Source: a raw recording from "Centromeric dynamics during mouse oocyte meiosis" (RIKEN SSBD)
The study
A collection of confocal time-lapses of live mouse oocytes in meiosis, covering SUMO, PIAS ligases, Sgo2 and PP2A at centromeres, and centromeric cohesion.

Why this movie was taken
It is one of a set of oocytes expressing tagged SUMO2 or SUMO3 in a conjugatable (gg) or non-conjugatable (ga) form, apparently for comparison. Going by the folder name, this one expresses SUMO3 ga, which should not be attachable to target proteins. Green is the tagged SUMO; magenta is not named for this set and is probably H2B-mCherry (chromosomes). Each frame is a maximum projection of 10 planes 2.7 µm apart, so depth is lost and overlapping objects merge. The field is 30 µm, 0.085 µm per pixel. There are 112 frames about 6.62 min apart, 0 to 734.4 min from the first frame; the meiotic stage at the start is not recorded. It is one of two recordings in the session, probably consecutive parts. Whole-field jumps are probably re-centring. Images are smoothed, gamma 0.8, with one fixed contrast per channel, so a weak channel can be mostly background; bleaching is uncorrected. One frame is missing and black. Nobody chose this recording for its content.

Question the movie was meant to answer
Where is non-conjugatable SUMO3 found relative to the chromosomes, and does this change during the recording?

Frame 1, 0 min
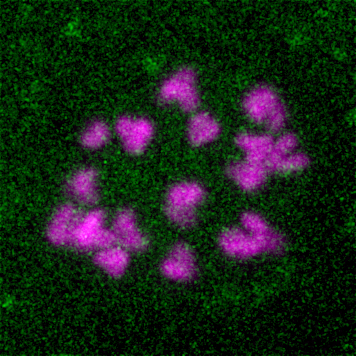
The mouse oocyte is in meiosis I, most likely prometaphase, with its chromosomes condensed and not yet gathered into a tight plate. The probable H2B label shows compact, lobed bodies, some overlapping in projection, scattered over roughly 22 µm with a loose centre. They are probably bivalents: a mouse oocyte has 20, each a pair of homologues held by crossovers and arm cohesion, with centromeres near the chromosome ends. No nuclear boundary is evident, so the envelope has probably broken down. A prometaphase ring or a plate seen end-on could look similar, and the spindle is unlabelled.

Normally the spindle aligns the bivalents, separase cleaves arm cohesin and homologues part, while Sgo2–PP2A protects centromeric cohesion until meiosis II (PMC5612927). SUMO modifies proteins by attaching through its C-terminal diglycine, helped by ligases such as PIAS. The ga mutation should block this attachment, so chromosomal signal would point to non-covalent binding or residual conjugation.

At present, tagged SUMO3 ga is weak and mostly diffuse, but the region holding the bivalents is about a third brighter than the cytoplasm just outside it. This could be soluble protein lingering where the nucleus was, or filling an organelle-poor spindle region; in other mouse oocytes mitochondria gather outside the spindle (PMC6959240). A few fuzzy patches lie mostly beyond the bivalents. Over the bivalents the signal is roughly 15% above the gaps between them, without distinct foci and with no centromere marker. Weak non-covalent binding is possible, but overlap or bleed-through could contribute. Later frames will test whether it persists.

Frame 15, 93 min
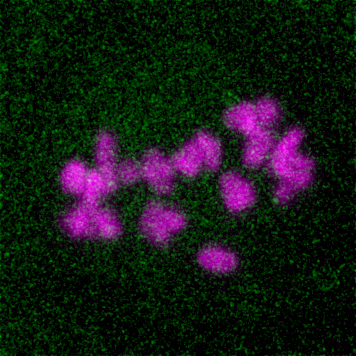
The bivalents first open into a clearer ring and then gather into a broad, uneven band, which supports prometaphase of meiosis I. Up to about 46 min they line a roughly 20 µm ring with few bivalents inside. By 60 min the ring is giving way, and by 93 min most lie in a band still about 22 µm long, with at least one bivalent apart from it. In other work on mouse oocytes, bivalents first form a belt around the young spindle, then congress as it becomes bipolar (PMC12457643). That probably fits here, but a belt turning from end-on to side-on would look similar in projection, and the spindle is unlabelled. No homologues have visibly separated.

SUMO3 ga stays diffuse and shows no stable chromosomal focus, and it dims by about a quarter by 93 min. The fuzzy cytoplasmic patches last until about 46 min and then fade. Dispersal, bleaching or a change of depth could explain both losses. The slight excess over the bivalents averages about 17% up to 46 min and only about 7% from 52 to 99 min, while the H2B signal holds steady. A weak association that declines as the bivalents congress is therefore possible, but it is broad and gives no support for centromeric enrichment.

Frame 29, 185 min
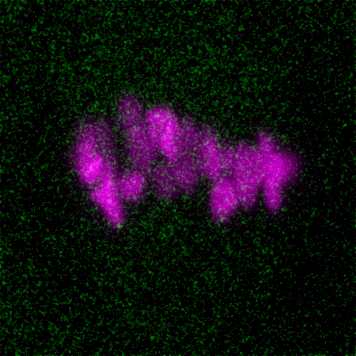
The oocyte's bivalents are congressing, and most now share one continuous band, consistent with late prometaphase I on a probably bipolar spindle. The outlying bivalent moves in between 106 and 126 min and has merged with the group by 139 min. The band is then about 9–10 µm wide until 179 min, though single bivalents still jut from it, one clearly at 165 min. Its length falls only from about 22 to 19 µm, and its edges stay ragged.

Many bivalents now lie lengthwise across the band, whereas more looked rounded at 93 min. This is what opposing pulls on homologous kinetochores would produce, resisted by crossovers and arm cohesion, so biorientation is probably under way, though neither kinetochores nor microtubules are labelled. Overlap in projection could also make composite bodies look elongated. No separating homologue sets appear, so there is no sign of anaphase I.

SUMO3 ga stays diffuse and keeps dimming, by roughly 40% around the chromosomes since 93 min, while H2B changes little. Loss of the soluble pool, bleaching or scattering could cause this. The slight excess over the bivalents shrinks to a few per cent and can no longer be told from background variation, so alignment brings no detectable centromeric recruitment, as expected if stable enrichment requires conjugation.

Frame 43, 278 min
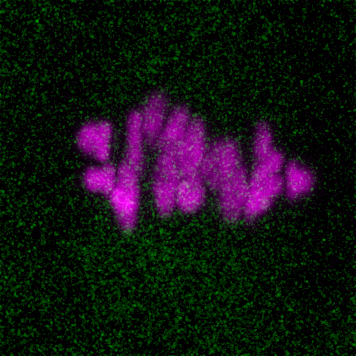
The oocyte is still holding its bivalents in meiosis I, and alignment remains dynamic rather than settling into a tight metaphase plate. The band loosens after 198 min, widening from about 11 to 14 µm by 238–251 min as gaps open between bivalents, then narrows again to about 11 µm by 265–278 min while its length stays near 20 µm. Bivalents shifting back and forth under kinetochore pulling could explain this, but so could a tilting spindle that briefly exposes the belt obliquely.

Many bivalents again lie lengthwise across the band, which strengthens the case for biorientation under tension. Compact bodies persist at both ends from 245 min; they are probably bivalents at the plate's rim seen in another orientation, though separated homologues cannot be excluded. No two sets move apart, so bulk arm cohesion has presumably not been cleaved and anaphase I has not begun.

SUMO3 ga remains diffuse. It reaches its weakest between about 200 and 258 min, at well under half its starting level, and recovers slightly by 278 min. The chromosomes are no brighter than the gaps between them, so this reorganisation brings no detectable centromeric enrichment.

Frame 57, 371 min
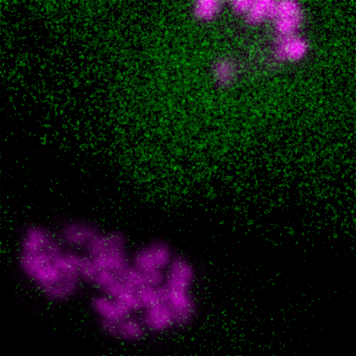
The oocyte has entered anaphase I: its band begins to open at 344 min, has split into two sets by 351 min, and the sets lie at least 25 µm apart by 357 min. This abrupt parting is what APC/C activation and separase cleavage of arm cohesin would produce, with spindle elongation adding to the distance. Until 337 min bivalents were still shifting, one jutting out at 311 min and another lying apart at the end of the band, so the oocyte divides without a tight plate; in other mouse oocytes the checkpoint responds only weakly to a few misaligned chromosomes (PMC3898714).

Several chromosomes trail at 351 min. One elongated body, lying along the division axis at 357 min, still trails the partly cropped far set at 371 min. It is probably a lagging homologue or an unseparated bivalent.

From 364 min the fully visible set lies in a region with little SUMO3 ga, and by 371 min it has spread there, probably in the forming first polar body, though no membrane is labelled. Diffuse SUMO3 ga had already about doubled between 278 and 337 min, before the homologues parted, perhaps as the spindle neared the cortex or as more protein accumulated. By 371 min it is brighter between the sets, suggesting cytoplasm or spindle midzone, although the changed field and depth could contribute. The chromosomes show no clear enrichment in either set.

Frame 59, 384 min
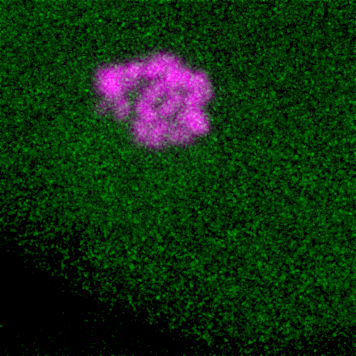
The oocyte is completing segregation in meiosis I, with its retained homologues gathered into a compact, ring-like cluster about 10 µm across, probably late anaphase or telophase I. The trailing body joins the edge of this set by 377 min and no separate straggler remains at 384 min, which fits late capture by the spindle, though overlap could hide one. Whether it was a lagging homologue or an intact bivalent stays open.

The other set thins into two groups at 377 min and is absent at 384 min. It has probably left the imaged depth as the view was re-centred, so this is not evidence of chromosome loss.

SUMO3 ga now surrounds the retained set on all sides and falls off at a broad edge, probably the oocyte margin. This supports the other set lying in the polar body and favours bulk cytoplasm over midzone enrichment. The chromosomes remain unenriched, and a single bright speck at 377 min, away from them, does not recur.

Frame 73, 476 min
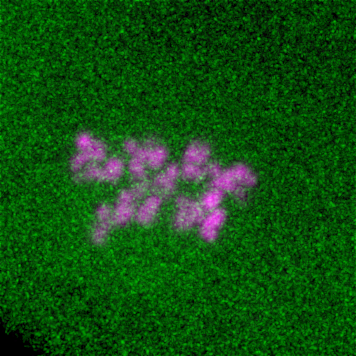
The oocyte has probably moved from telophase I into prometaphase II without an intervening interphase, as mammalian oocytes normally do (PMC4418673). The compact set persists at 397 min, resolves into individual lobes by 417 min, then opens rapidly, reaching about 18 µm across by 443 min. Chromosomes stay condensed and no nucleus is evident, so a meiosis II spindle is probably forming and spreading them, although it is unlabelled.

Many chromosomes look two-lobed, as expected of sister chromatids joined at centromeres, where Sgo2–PP2A would have spared cohesin at anaphase I. Overlap prevents counting, so some early chromatid separation cannot be excluded. About three bodies lie apart at 450–457 min and two at 463 min; by 470 min no outlier is visible, and by 476 min the chromosomes form a loose band about 16 by 9 µm. This suggests congression, though spindle rotation could contribute. The band's two ragged rows remain bridged, so this is not clear anaphase II.

SUMO3 ga stays diffuse, holding a plateau until about 456 min and then brightening again. A speck near one chromosome at about 430–443 min is close to noise and gone by 450 min. The other chromosomes show nothing similar, so there is no sign of a general centromeric site.

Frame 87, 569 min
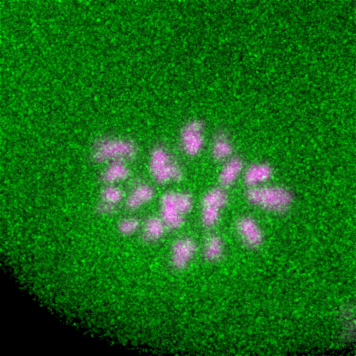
The oocyte remains in meiosis II with condensed chromosomes that have not settled into a stable tight plate. The group opens at 490 min, becomes a narrower oblique band at 509 min, spreads at 523 min, partly narrows at 536 min, then stays open, about 17 by 13 µm at 569 min. The band at 476 min was therefore not lasting congression. A rocking or turning spindle, with a loose plate now seen obliquely or end-on, could explain this; so could weakly aligned chromosomes in prometaphase II.

Roughly 17–20 bodies are now resolvable, some composite. That is close to the 20 dyads expected and far from 40 single chromatids, so centromeric cohesion is probably largely intact and anaphase II has not begun.

H2B-positive material enters near the oocyte margin from 523 min, probably polar-body chromatin.

Diffuse SUMO3 ga is brighter by 569 min, through continued expression or a changed imaging depth. It fills the gaps between chromosomes, and its overlap with them marks no consistent centromeric site.

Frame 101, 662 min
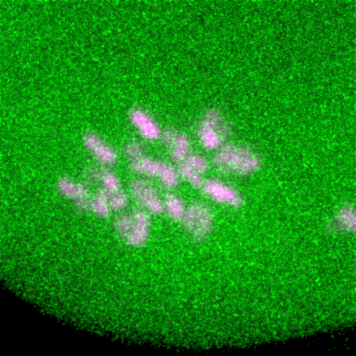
The oocyte stays in meiosis II, its condensed chromosomes rearranging without a stable tight plate or segregation. They form two loose oblique rows at 615 min, but bodies bridge these and the gap fills by 648 min, so this was not anaphase II. At 662 min the group is about 17 by 12 µm, little changed overall, but many rod-shaped chromosomes now share an oblique orientation. Common pulling along a spindle axis could explain this, although spindle rotation would also reorient them in projection.

Paler, rounded bodies are probably dyads seen end-on or overlapping. Slightly more small bodies resolve at 648 min, perhaps sister lobes; a few separated chromatids cannot be excluded, but there is no general loss of centromeric cohesion.

H2B-positive material is seen at 582 and 589 min as a compact body at or beyond the oocyte margin, where SUMO3 ga is absent, with paler material continuing inward over the cytoplasm. That is how chromatin in a polar body lying partly above or below the oocyte would look. The paler body over SUMO3 ga-rich cytoplasm at 655 and 662 min is probably the same chromatin, although a stray chromosome cannot be excluded.

Diffuse SUMO3 ga keeps brightening, consistent with continued expression or changed depth, without persistent centromeric enrichment.

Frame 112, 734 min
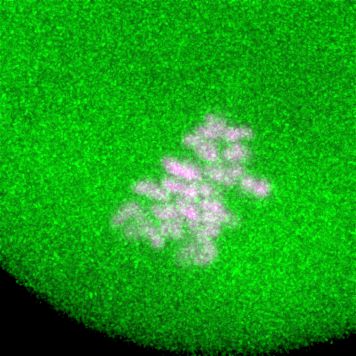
The oocyte's chromosomes finally become ordered in meiosis II, suggesting late prometaphase or approach to metaphase II. The group shortens first, from about 17 to 15 µm between 675 and 701 min while staying about 12 µm across, then narrows by 721 min into an oblique band, about 14 by 9 µm at 734 min. Many rods lie across it, some two-lobed, as expected of sister chromatids bioriented under tension and held by centromeric cohesin. This strengthens the earlier pulling interpretation, although a turning spindle could contribute by showing the plate more edge-on. One body juts out, but no two sets part, consistent with preserved centromeric cohesion and the known metaphase II arrest of unfertilised mouse oocytes.

The H2B-positive body reappears near the margin from 708 to 721 min, paler and more diffuse than the aligned chromosomes. This favours polar-body chromatin over a stray chromosome, without settling it.

SUMO3 ga remains diffuse and bright, without recurring chromosomal foci; signal over the chromosomes is within about 5% of its surroundings. Across the recording, neither alignment nor anaphase I brings detectable stable centromeric enrichment, consistent with conjugation being required; weak binding could remain hidden.

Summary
The oocyte makes one reductional division and then keeps its chromosomes condensed. In meiosis I, a probably bipolar spindle pulls homologues apart against crossovers and arm cohesion. The bivalents form a ring until about 46 min, gather into a band by 93 min and mostly share one continuous band by 139–185 min. It is tightest, about 9–10 µm wide, at 139–179 min, then loosens and stays ragged. The band starts to open at 344 min and has split into two sets by 351 min, as expected when separase cleaves arm cohesin, with one body trailing. By 384 min the retained set is compact. It opens again by 443 min without a visible nucleus, so the oocyte probably enters meiosis II directly. About 17–20 bodies at 569 min suggest that sister chromatids mostly remain joined, presumably because Sgo2–PP2A protected centromeric cohesin. The chromosomes stay loosely arranged until about 701 min, then form an oblique band by 721–734 min, without anaphase II. The spindle, kinetochores and cohesin are unlabelled, so these mechanisms are inferred.

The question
SUMO3 ga is mainly diffuse around the chromosomes, with no stable chromosomal or centromeric foci detected at any stage. Early on it is about a third brighter in the region holding the bivalents than just outside, and about 17% brighter over the bivalents than between them. That slight, broad excess fades to a few per cent by 105–151 min, and from 384 to 734 min the chromosomes stay within about 10% of their surroundings. The conjugatable forms behave differently: in one SUMO3 gg and one SUMO2 gg oocyte from the same set, SUMO concentrates on the chromosomes from around anaphase I, averaging two to three times the surroundings, with discrete foci into early meiosis II that later fade. The same stages in this oocyte, and in a second SUMO3 ga oocyte, show no comparable accumulation. This fits chromosomal accumulation requiring conjugation. Only a few oocytes were compared, expression levels differ and no centromere marker is present, so weak non-covalent binding could remain hidden, and calling the gg foci centromeric would be a guess.

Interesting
1. Anaphase I begins without a tight plate, and one body trails at 357–371 min. The checkpoint may have tolerated misalignment, or a bivalent resolved late. I am confident of the trailing body, not its identity. Kinetochore and spindle labels with full z-stacks, followed by chromosome counts in spreads, would test this.

2. Meiosis II chromosomes repeatedly narrow and spread from about 476 to 701 min. Attachments could be maturing slowly, the spindle could be turning, or SUMO3 ga could interfere with endogenous SUMO. The SUMO3 gg oocyte is also still spread about 190 min after anaphase I, so spreading alone is not peculiar to ga; whether its long duration here is remains open. Labelled tubulin and comparison with uninjected, gg and ga oocytes, matched for expression where possible, would separate these.

3. Diffuse SUMO3 ga falls to well under half by about 200–258 min, then rises from before anaphase I, holds a plateau at about 397–456 min, and roughly triples by 734 min. The H2B signal does not follow this, so imaging depth alone is an unlikely cause, though the two labels may bleach and scatter differently. In the second SUMO3 ga oocyte, which divides roughly 170 min later, the rise is also later, around its own anaphase. This ties the rise to meiotic progress rather than time alone; spindle movement to the cortex, new translation or slower turnover are candidates. A co-expressed inert fluorescent protein would control for depth and general expression, and blocking translation after meiosis II entry would test synthesis.

